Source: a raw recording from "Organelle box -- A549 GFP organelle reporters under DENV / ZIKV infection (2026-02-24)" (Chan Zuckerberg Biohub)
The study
Live human lung adenocarcinoma cells (A549), each well carrying one GFP-tagged organelle marker, were imaged in 3D every 6 h on a spinning-disk confocal: two uninfected replicate wells, one with dengue virus and one with Zika virus. The collection allows organelles and cell shape to be compared with and without infection. No virus dose is given.

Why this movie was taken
It is one of 17 uninfected control fields for this marker, from well B6; nobody chose it for what it shows. Left panel: GFP-tagged PEX3, a peroxisome marker, as a maximum projection that may not span the whole cell depth, shown with gamma 0.7 and fixed contrast; the brightest parts can saturate. Right panel: label-free phase of the same field, one plane. There are only 4 frames, at 0, 6, 12 and 18 h after the first; the archive says only that filming began a few hours after virus was added to the infected wells. Scale 0.352 µm per pixel. Cells can move, divide or detach unseen between frames. Bleaching, drift and focus are not corrected. No channel reports infection.

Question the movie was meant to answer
Without virus, what do the number, shape and arrangement of the cells and the amount and distribution of the PEX3 signal look like over 18 h, and do they change?

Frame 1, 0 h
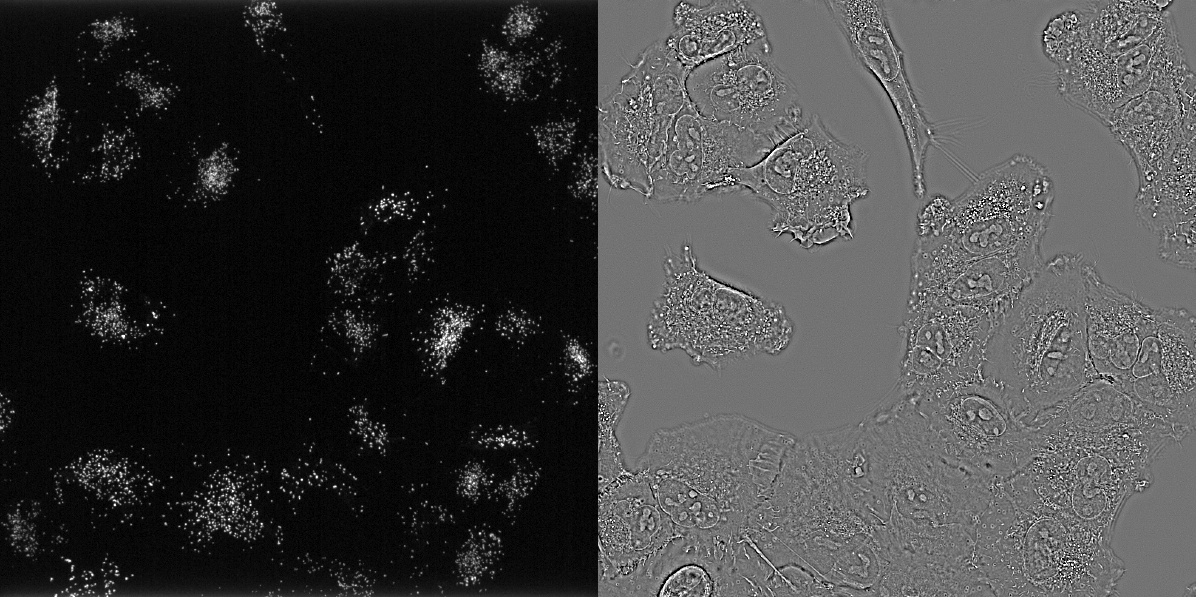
These A549 cells are epithelial-like lung carcinoma cells carrying GFP-tagged PEX3, a peroxisomal membrane protein. From other work, PEX3 docks the chaperone PEX19, which delivers newly made membrane proteins, so it is needed to build and maintain peroxisomes. These organelles break down very-long-chain fatty acids, help make ether lipids, handle hydrogen peroxide and host some of the antiviral adaptor MAVS. Flavivirus capsid proteins have been reported to bind PEX19 and reduce peroxisome numbers, so this uninfected field shows how much the population varies and drifts without virus.

The cells now form subconfluent islands with free edges facing open substrate. Most are well spread, and their visible nuclei with distinct nucleoli indicate interphase. One spindle-shaped cell stretches toward the central island, with fine processes beside its narrow end that could be filopodia or retraction fibres.

PEX3 marks discrete puncta, consistent with separate peroxisomes, concentrated in the cell body with fewer toward the margins; a sparse row extends along the spindle cell. Microtubule-based transport probably maintains this arrangement. Neighbours already differ: one central-island cell is densely packed with bright puncta, whereas the cell at the island's tip has fewer, well-separated bright ones. Expression, peroxisome number and cell thickness could all contribute, so uneven signal alone would not indicate infection.

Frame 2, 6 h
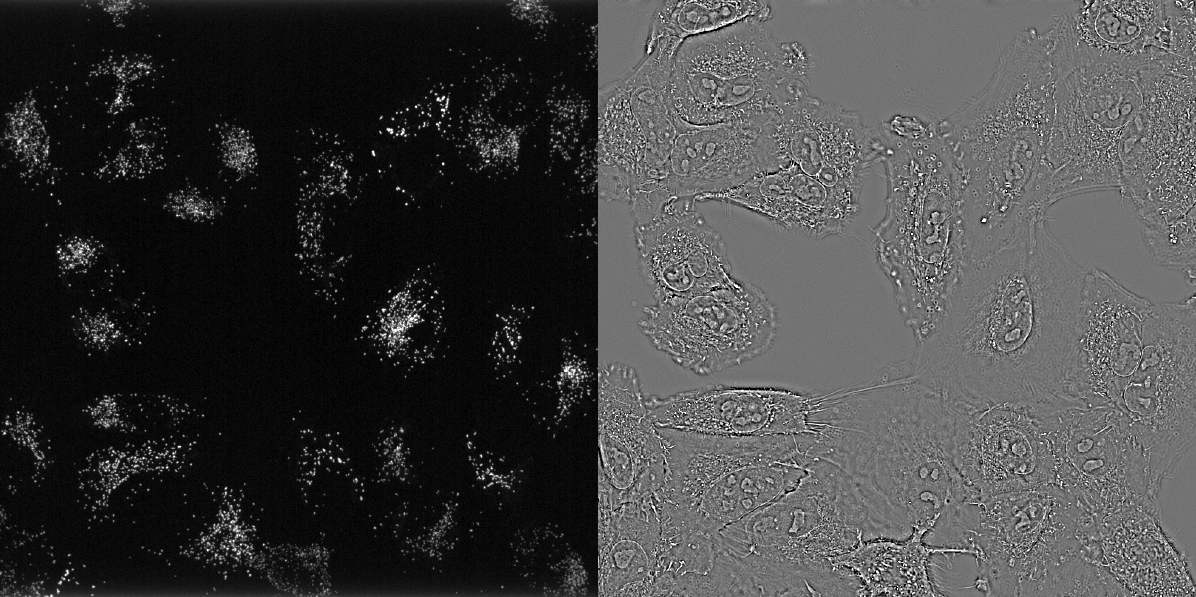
Without virus, the cells are migrating, spreading and almost certainly cycling; bare substrate has fallen from about 30% to 17% of the field. The central island has loosened: a cell with the former tip cell's sparse, unusually bright peroxisomes now lies flat against the right-hand island, helping bridge the gap, while an elongated cell stands at the free edge. The spindle cell is no longer identifiable. Fine fibres trail from another elongated cell near the lower sheet, probably retraction fibres.

A cell at the lower margin has pulled in, leaving concave edges held by spikes and fibres. No nuclear outline is visible, and short rods surround a clear centre, so it is probably in mitosis, though the field's edge cuts it off. Its PEX3 puncta are fine, scattered and dimmer than its neighbours'.

The isolated cell has become a touching pair, each with its own PEX3 cluster, and a cell at the upper-left island's edge likewise appears as two. Division is possible but not shown: the isolated cell already had two adjacent nuclear outlines at 0 h, and each new cluster carries more than half of the earlier cell's signal. Separation of overlapping cells or arrival of neighbours fits too.

PEX3 remains punctate, with no field-wide loss. The densely packed cell keeps its rich population, now spread around a peroxisome-poor nuclear area. Most of the sparse, bright cell's puncta are no larger than before, but a few are bigger and elongated, perhaps growing or clustered peroxisomes.

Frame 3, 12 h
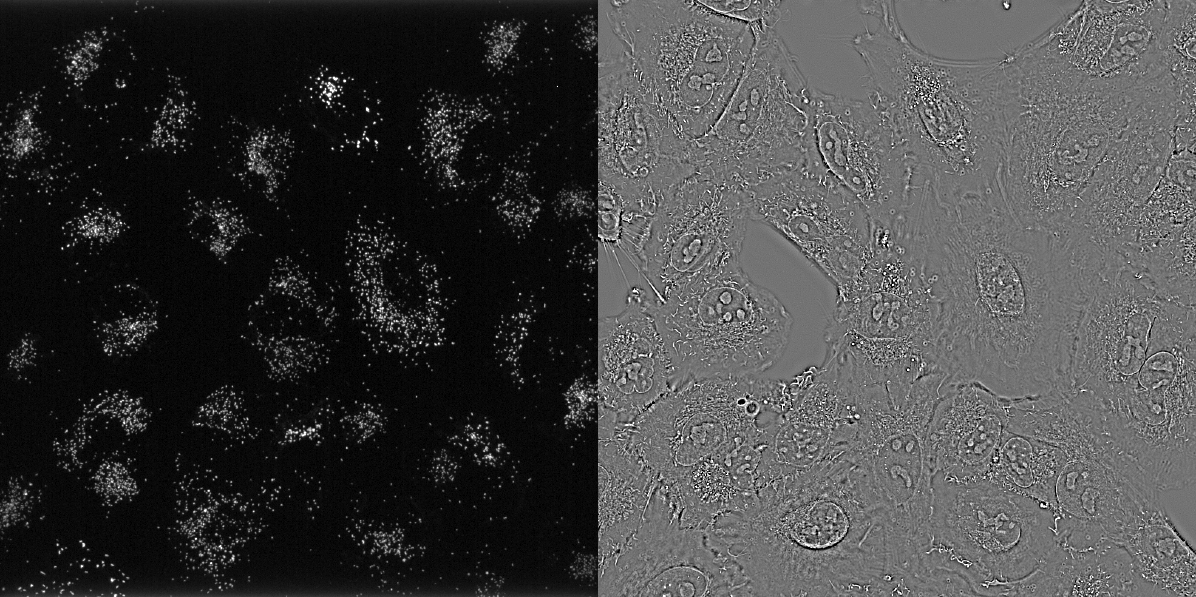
The uninfected cells have closed most of the open substrate, merging their islands into a nearly continuous sheet; only about 6% of the field is still bare. A central pore of roughly 750-1,000 µm², a smooth, arc-edged gap at the upper margin and a second opening beside it make up most of what remains, with small patches at the side margins. Migration and flattening probably did most of this. There also seem to be a few more PEX3 clusters, but division and arrivals from outside the field cannot be separated. One lower cell has a sharply outlined, round, granular nucleus, possibly approaching mitosis, though no mitotic figure is visible.

Peroxisomes redistribute as cells change shape. The probable descendant or continuation of the densely packed cell is now very broad, its puncta spread in a wide crescent around the nucleus. Its total PEX3 signal is no lower than at 6 h, so the less concentrated pattern reflects spreading and not peroxisome loss, if this is the same cell. Several neighbours likewise hold their puncta to one side of the nucleus. The sparse, bright phenotype persists in what is probably the same cell, now between the two upper gaps. Overall, PEX3 stays punctate without field-wide decline.

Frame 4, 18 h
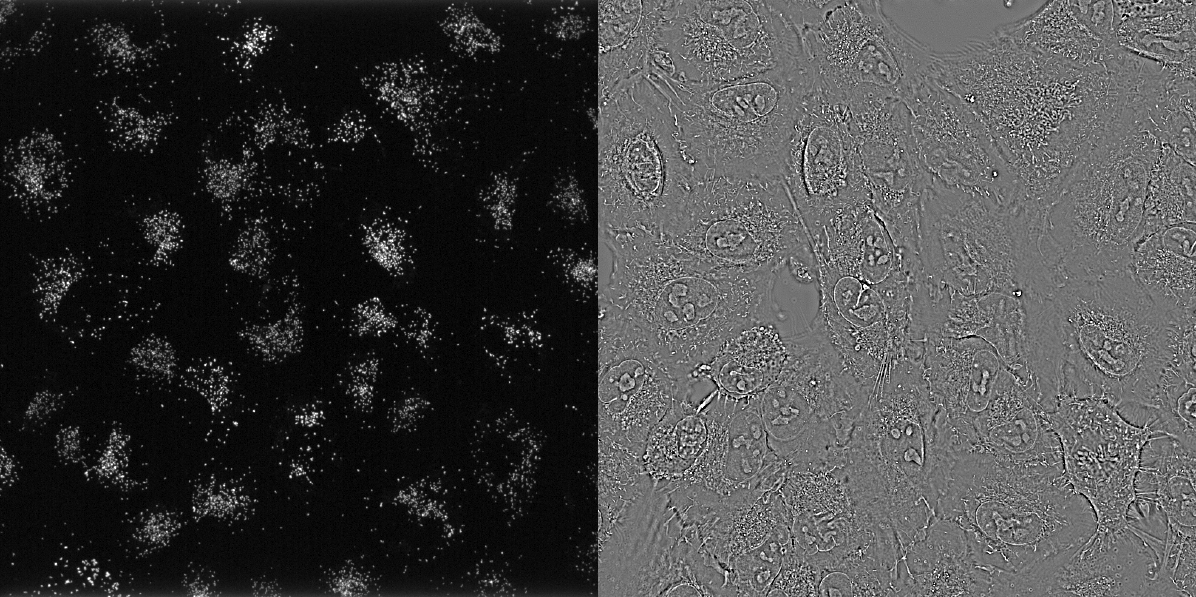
The uninfected sheet has almost sealed: cells around the central pore have moved in until only a small opening of roughly 100-250 µm² remains, and the upper gap has shrunk. A cell is dividing inside the sheet. One lower-right cell has drawn in its margins, leaving concave edges tethered by pointed attachments and fibres; it has no nuclear outline, and short, rod-like chromosomes gather in a band near its middle, as in prometaphase or early metaphase. In other cells, adhesions disassemble at mitotic entry, so margins retract and leave fibres before the cell rounds (PMC9106588); this cell still looks flat. Its dim peroxisomes are nearly absent from the chromosome region and lie mostly to one side, without the two clear spindle-pole clusters reported in HEK293 and HeLa cells (PMC2633614). Elsewhere, two compact granular cells are joined by thin strands, either retraction fibres or a link left by division; their nuclei look different, so they need not be sisters.

The very broad cell's peroxisome crescent is gone, and three compact PEX3 clusters occupy that region. Together they carry about as much signal as the crescent did, which fits division but could be coincidence; retraction or exchange of neighbours remains possible. Two clusters now lie near the earlier round-nucleus cell, compatible with division but not proof of it.

PEX3 stays punctate, with no field-wide loss. Large, bright, sparse puncta persist in the lower-left corner, and a broad cell left of the opening gathers most of its peroxisomes on the far side of its nucleus. So without virus, peroxisome layout changes with cell shape, crowding and probably the cell cycle; infected wells must exceed that baseline.

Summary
PEX3 sits in the peroxisomal membrane and, from other work, helps import the membrane proteins that peroxisomes need. Peroxisomes move along microtubules in mammalian cells (PMC5888202), so their layout should follow cell shape.

At 0 h, spread, mostly interphase A549 cells formed islands with free edges, and each held discrete PEX3 puncta mostly in its cell body. By 6 h the islands had loosened and cells had moved into the gaps. An isolated cell, already showing two nuclear outlines, had become a touching pair, and a contracted cell at the lower margin was probably in mitosis. By 12 h migration, flattening and added cells had merged the islands, and one densely packed cell had probably become very broad, its peroxisomes spread in a crescent around the nucleus without loss of signal. By 18 h only a small opening and a smaller upper gap remained, compact clusters had replaced the crescent, and one contracted cell showed condensed chromosomes, so cells do divide in this field.

PEX3 stayed punctate throughout. Cells differed widely in the number, brightness and spacing of their peroxisomes, and a sparse, bright pattern recurred in the lower-left corner in all four frames.

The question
The movie answers much of it. Uninfected cells move from islands to near confluence: bare substrate falls from about 30% to 17%, 6% and 1-3%. Visible cells rise from roughly 28 to 39 by eye; mitosis contributes, but its share cannot be separated from arrivals. Cells change from edge-bearing or elongated forms to mostly packed, flat ones, with a few contracted exceptions. Total PEX3 signal rises about 30% and resolvable puncta about 40%, close to the rise in cells, so there is no field-wide loss and no clear change per cell. Its layout changes with shape, most clearly from 6 to 18 h. Three other uninfected fields, one from this well and two from another, also filled in and gained signal (about 18-49%). Signal per individual cell is unresolved because cell thickness varies, bright puncta saturate, crowded puncta merge and the projection may miss depth. Four control fields cannot show what infection does.

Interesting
1. Two contracted cells with concave, spiky edges, at the lower margin at 6 h and at lower right at 18 h, have dim, fine, scattered PEX3 puncta, about 60-75% of the field's typical brightness. The later one contains condensed chromosomes; the earlier one probably does. An hourglass-shaped, dividing pair in another field of this well is dimmer still, so mitosis could explain the pattern, through smaller peroxisomes or because the cell rises partly out of the imaged depth. Few cells were seen. Imaging every 5-10 min with a DNA dye and full depth would test this.

2. A few cells keep sparse, large, bright puncta for hours. This could reflect reduced peroxisome fission, clustering, or different tagged-PEX3 expression. Persistence is fairly secure in the corner, but the cause is a guess. Lineage tracking, PMP70 and catalase staining, and super-resolution imaging could separate these.

3. The upper gap keeps a smooth, concave edge at 12 and 18 h while its visible area shrinks from about 800 to 500 µm², whereas some earlier free edges were ruffled. In other epithelia, concave edges close by purse-string-like contraction and convex ones by crawling (PMC12527913), so an actomyosin cable spanning several cells could act here, though crawling is still possible. My confidence is low. Actin and myosin imaging, laser cutting of the edge, and Rac or myosin inhibition would distinguish them.

